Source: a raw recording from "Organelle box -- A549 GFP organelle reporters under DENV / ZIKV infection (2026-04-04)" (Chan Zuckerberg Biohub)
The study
Live A549 human lung adenocarcinoma cells, each well carrying one GFP-tagged organelle marker, were imaged in 3D every 6 hours under three conditions: uninfected, Dengue-virus-infected or Zika-virus-infected. The collection allows organelles and cell appearance to be compared across conditions over time.

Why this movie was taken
It is one of 8 uninfected control fields filmed with this marker, all in well C1; the infected comparisons are in wells C2 (Dengue) and C3 (Zika). Left panel: GFP-tagged NCLN, a marker for endoplasmic reticulum, shown as a maximum projection that may not span the cells' whole depth (gamma 0.7, fixed contrast; brightest parts can saturate). Right panel: label-free phase of the same field, one plane, reconstructed from brightfield. Scale 0.352 µm per pixel. Only 5 frames, at 0, 6, 12, 18 and 24 h after the first frame; cells can move, divide or detach unseen between frames. No virus was given to this well, and no nuclear, membrane or infection channel is shown. No correction for bleaching, drift or focus was added. Fields of one well may overlap and are not independent replicates. The field was not chosen for what it shows and may be uneventful.

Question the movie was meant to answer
Without virus, do the ER reporter's brightness and distribution, and the cells' number, shape and arrangement, change over 24 h, and if so how?

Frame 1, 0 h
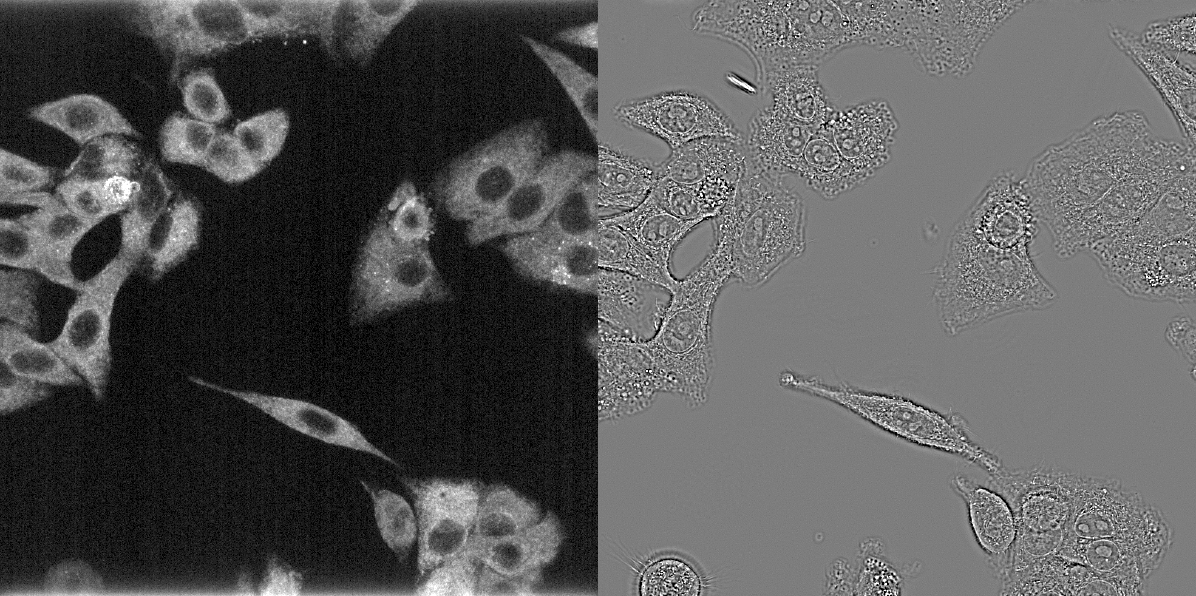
These A549 cells are lung-derived epithelial cancer cells that spread, crawl and divide on the dish, forming loose islands. Each carries GFP-tagged NCLN (nicalin), an ER membrane protein known from other work to belong to a complex that helps insert multi-spanning proteins at the translocon (PMC7505659). The reporter therefore marks where ER membrane lies, though its brightness also depends on expression and cell thickness. Dengue and Zika viruses build their replication sites from ER membrane, so this virus-free well tests how much the ER and the culture change on their own through growth, movement and death.

At the start the culture is subconfluent, with flat islands, open substrate and a lone spindle-shaped cell. In most cells NCLN fills the cytoplasm as a fine haze, leaves the nucleus dark and fades toward the thin margins, as expected for an ER network too fine to resolve here. A few cells hold bright puncta; the brightest form a saturated patch beside a nucleus in the left island, over coarse granules in phase, so vesicles or engulfed debris are possible. A compact, blebbed cell on or beside a spread neighbour has a dense NCLN ring around an intact nucleus. It may be stressed, or simply thick and not yet spread. A round cell fringed with fine fibres may be mitotic or detaching; without a DNA label, one frame cannot decide.

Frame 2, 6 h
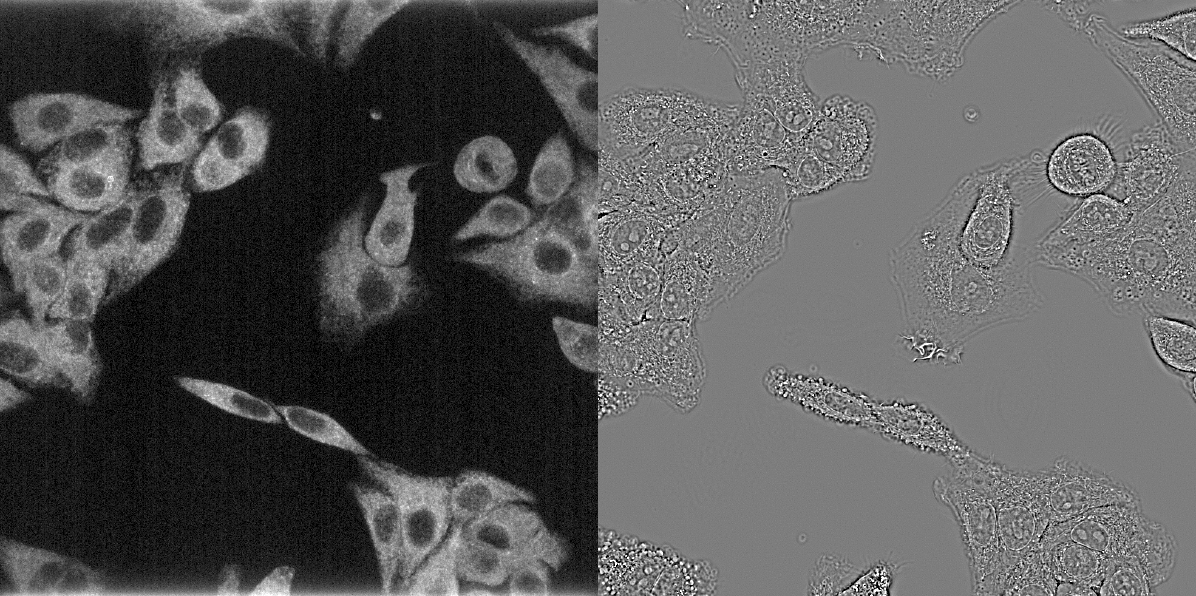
Over these six hours the culture grows and closes up its islands, while NCLN keeps its fine cytoplasmic distribution at broadly similar brightness. The lone spindle cell is replaced by two slim cells joined end to end, each with its own dark nucleus, so it most likely divided unseen. The round cell on fine fibres has likewise given way to flat cytoplasm with two adjacent nuclei parted by a thin NCLN-lined border, so it was probably mitotic and its daughters have respread, although one binucleate cell is possible. Beside the right-hand island, another cell has rounded up on retraction fibres. Its ER reporter surrounds a narrow dark band instead of an oval nucleus, probably the space taken by aligned chromosomes in metaphase. The left island's cells have crept together and filled the gap between them.

The very bright patch in that island has shrunk to a small bright ring near a nucleus, while coarse granules remain beside it in phase. That fits vesicles or engulfed debris losing their signal, and gives no clear evidence of a cell dying there. The compact ringed cell on its spread neighbour probably became the smooth, elongated cell now there, as expected if it was viable and spreading.

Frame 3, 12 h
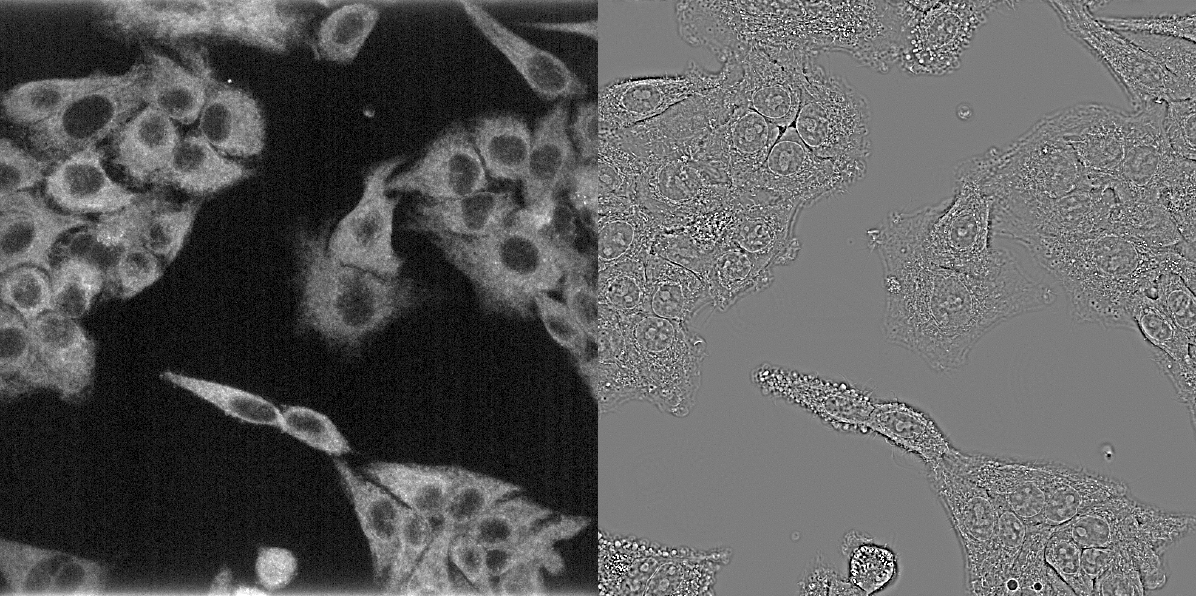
The culture keeps growing and spreading, and a probable mitosis seems to have been completed. The rounded cell with the dark central band has gone, and the right-hand island's edge holds about one extra flat cell beyond that replacement. Its chromosomes most likely separated and the daughters respread, each with NCLN-marked ER around an oval nucleus, though the division itself went unseen. The island has also advanced, and one of its cells now reaches the tip of the elongated cell in the central pair. That cell has flattened and meets its neighbour along a sharp border, so it was probably healthy and still spreading.

The two slim cells remain end to end after six hours. Since abscission takes about two hours on average in sparse HeLa cells (PMC4475061), they are probably now separate cells still adhering, not in delayed cytokinesis.

Near the lower island, a cell has rounded up with dense NCLN and no clear nuclear void. It is probably the dense, coarsely granular cell previously cut by the field's edge, so its density came before the rounding; mitosis, detachment or stress is possible. Elsewhere the ER keeps its fine distribution and similar brightness.

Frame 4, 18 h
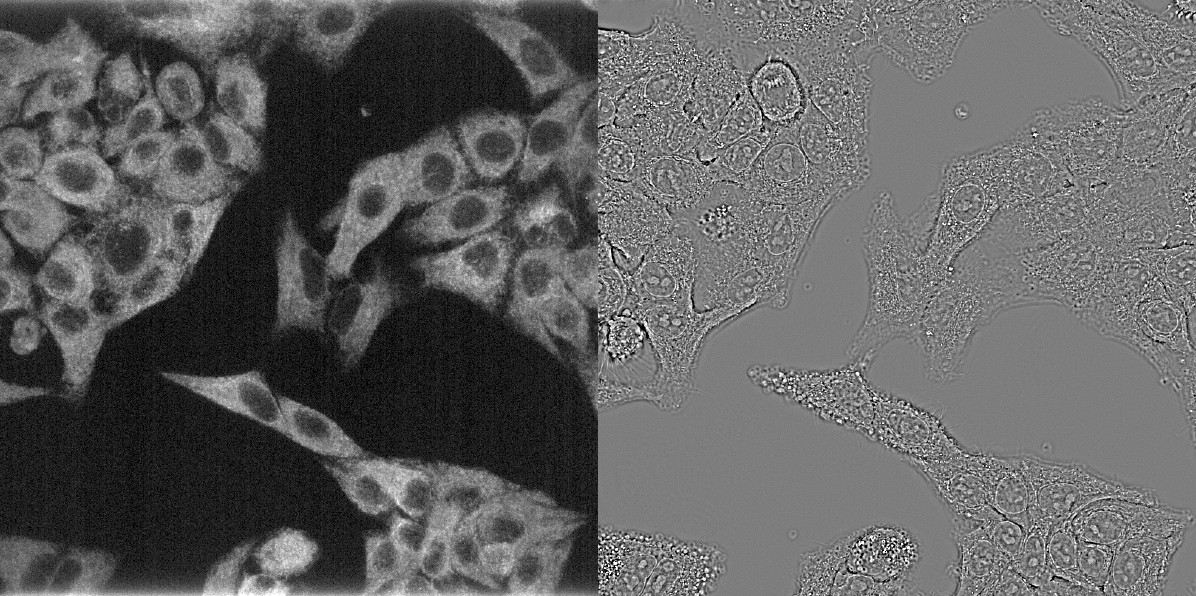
The culture is still proliferating and joining up, with NCLN keeping its fine, nucleus-sparing distribution at similar brightness. In the left island, now more crowded, a cell has rounded up and its ER reporter surrounds an irregular central gap. Phase shows a textured bar across one end of that gap, next to a smooth zone. These are probably condensed chromosomes in metaphase or early anaphase and the spindle region, from which ER is largely excluded in mitotic human cells (PMC9066052).

Between the islands, the elongated cell has joined the right-hand group, while two narrower cells with nuclei flanking a shared border occupy its flat neighbour's place. That neighbour probably divided unseen, though an incoming cell is possible. The slim end-to-end pair persists; its upper cell has broadened and a thin process from it meets one of these two.

The dense cell near the lower island has respread, its bright area growing from about 100 to 175–200 square micrometres, and remains coarsely granular and rich in NCLN. Respreading argues against ongoing death; transient rounding of a living cell is likelier. A small, lumpy NCLN-bearing body, about 10–14 micrometres across, hangs on retraction fibres at the left island's margin. Its blebs and small size suggest a dying cell, as expected occasionally without virus, but a dividing or newly divided cell is not excluded.

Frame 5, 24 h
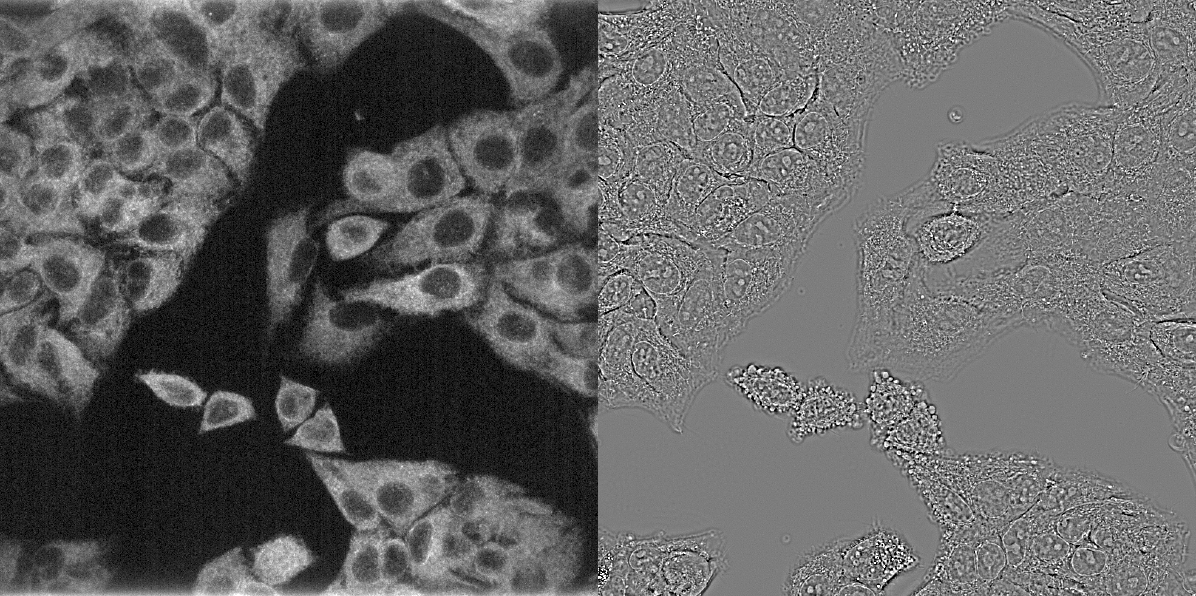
The uninfected culture ends the day still proliferating. The slim end-to-end pair has been replaced by two adjacent pairs of small, thick cells, each with NCLN-marked ER around its own nucleus. Both cells most likely divided unseen and the four daughters have not yet respread. This supports the earlier view that they were separate cells, and sisters dividing within the same six hours fits the similar cycle lengths measured in leukaemia sister cells (PMC6303304). A probable third division occurred where the elongated cell joined the right-hand group: two cells, one compact, occupy its place, and in phase a thin bridge, possibly a midbody, still links them.

In the left island, the rounded cell with the bar has given way to flat cells, as expected if it completed mitosis. Where the lumpy marginal body sat, two flat cells with neighbouring nuclei now lie; it may have died and been covered, or divided. The dense cell near the lower island stays spread and granular, with nucleolus-like bodies visible in phase, so it is probably alive with ER lying over its nucleus.

Across this field, NCLN keeps its fine, nucleus-sparing pattern. It looks brighter in compact cells, probably because their ER is stacked deeper, but also in one flat, tapering cell of the right-hand group, so expression probably differs too. Cell number, shape and contacts change considerably without virus.

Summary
A549 cells crawl, spread, divide and perhaps occasionally die. NCLN, an ER membrane protein linked in other work to membrane-protein insertion, shows how their ER follows these shape changes. At 0 h, separate islands surround open substrate and a lone spindle cell. By 6 h that cell and a rounded cell have each been replaced by two nuclei, most likely by unseen divisions, and another rounded cell beside the right-hand island excludes NCLN from a central band, probably its aligned chromosomes. By 12 h flat cells occupy its place, consistent with completed mitosis. By 18 h the elongated cell has joined that island, and another probable mitotic cell appears in the left island. By 24 h flat cells have replaced it, and the slim pair has become four small cells. Throughout, spread cells keep a fine, nucleus-sparing ER. Growth and spreading, including beyond the field's edges, fill much of the open substrate. One small blebbed body at 18 h is the best candidate for death, but division is not excluded.

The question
This movie answers the question partly. Without virus, NCLN's distribution stays fine, cytoplasmic and nucleus-sparing at 0, 6, 12, 18 and 24 h, with no evident culture-wide redistribution. Mean signal over the cell area drifts down by roughly a tenth in 24 h, and by a similar 10–14% in three other fields of this well; bleaching, cell thinning or lower expression could cause this. Individual cells vary more: compact cells look brighter, probably because their ER is deeper, and one flat cell at 24 h is brighter than its neighbours, suggesting differing expression. Cell-covered area rises from about 47% to 73%. Cell number rises clearly, perhaps roughly doubling by eye between 0 and 24 h, although migration contributes; other work reports a 19 h doubling time for A549 (PMC6039982). Islands enlarge, crowd and meet, and cells switch between spindle, round and flat shapes. One field without bleaching correction or a nuclear label cannot establish constant expression per cell or exclude fine ER remodelling, and it cannot show virus effects.

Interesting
1. The slim cells' lineage looks coarsely granular in phase from 6 to 24 h, through another probable division, unlike most island cells. Round beads along the cell margins favour surface blebs, but lipid droplets, vesicles or greater thickness could contribute. The texture is clear; its cause is uncertain. Lipid and membrane dyes with denser time-lapse would distinguish these.

2. The slim pair probably divided within the same six hours, between 18 and 24 h. That suggests similar sister cell cycles, 12 to 24 h after their own birth. Confidence is moderate because neither division was seen. Imaging every ten minutes with a nuclear marker, across many sister pairs and unrelated controls, would test it.

3. A dense, granular cell near the lower island shows bright NCLN without a clear nuclear void from 12 to 24 h. It is round at 12 h but has spread to nearly twice the bright area by 18 h and stays spread, with nucleolus-like bodies in phase at 24 h. It is therefore probably living and thick, with ER overlying its nucleus in projection, though stress is possible and its identity between frames is assumed. Single optical sections, DNA staining and a caspase reporter would help.

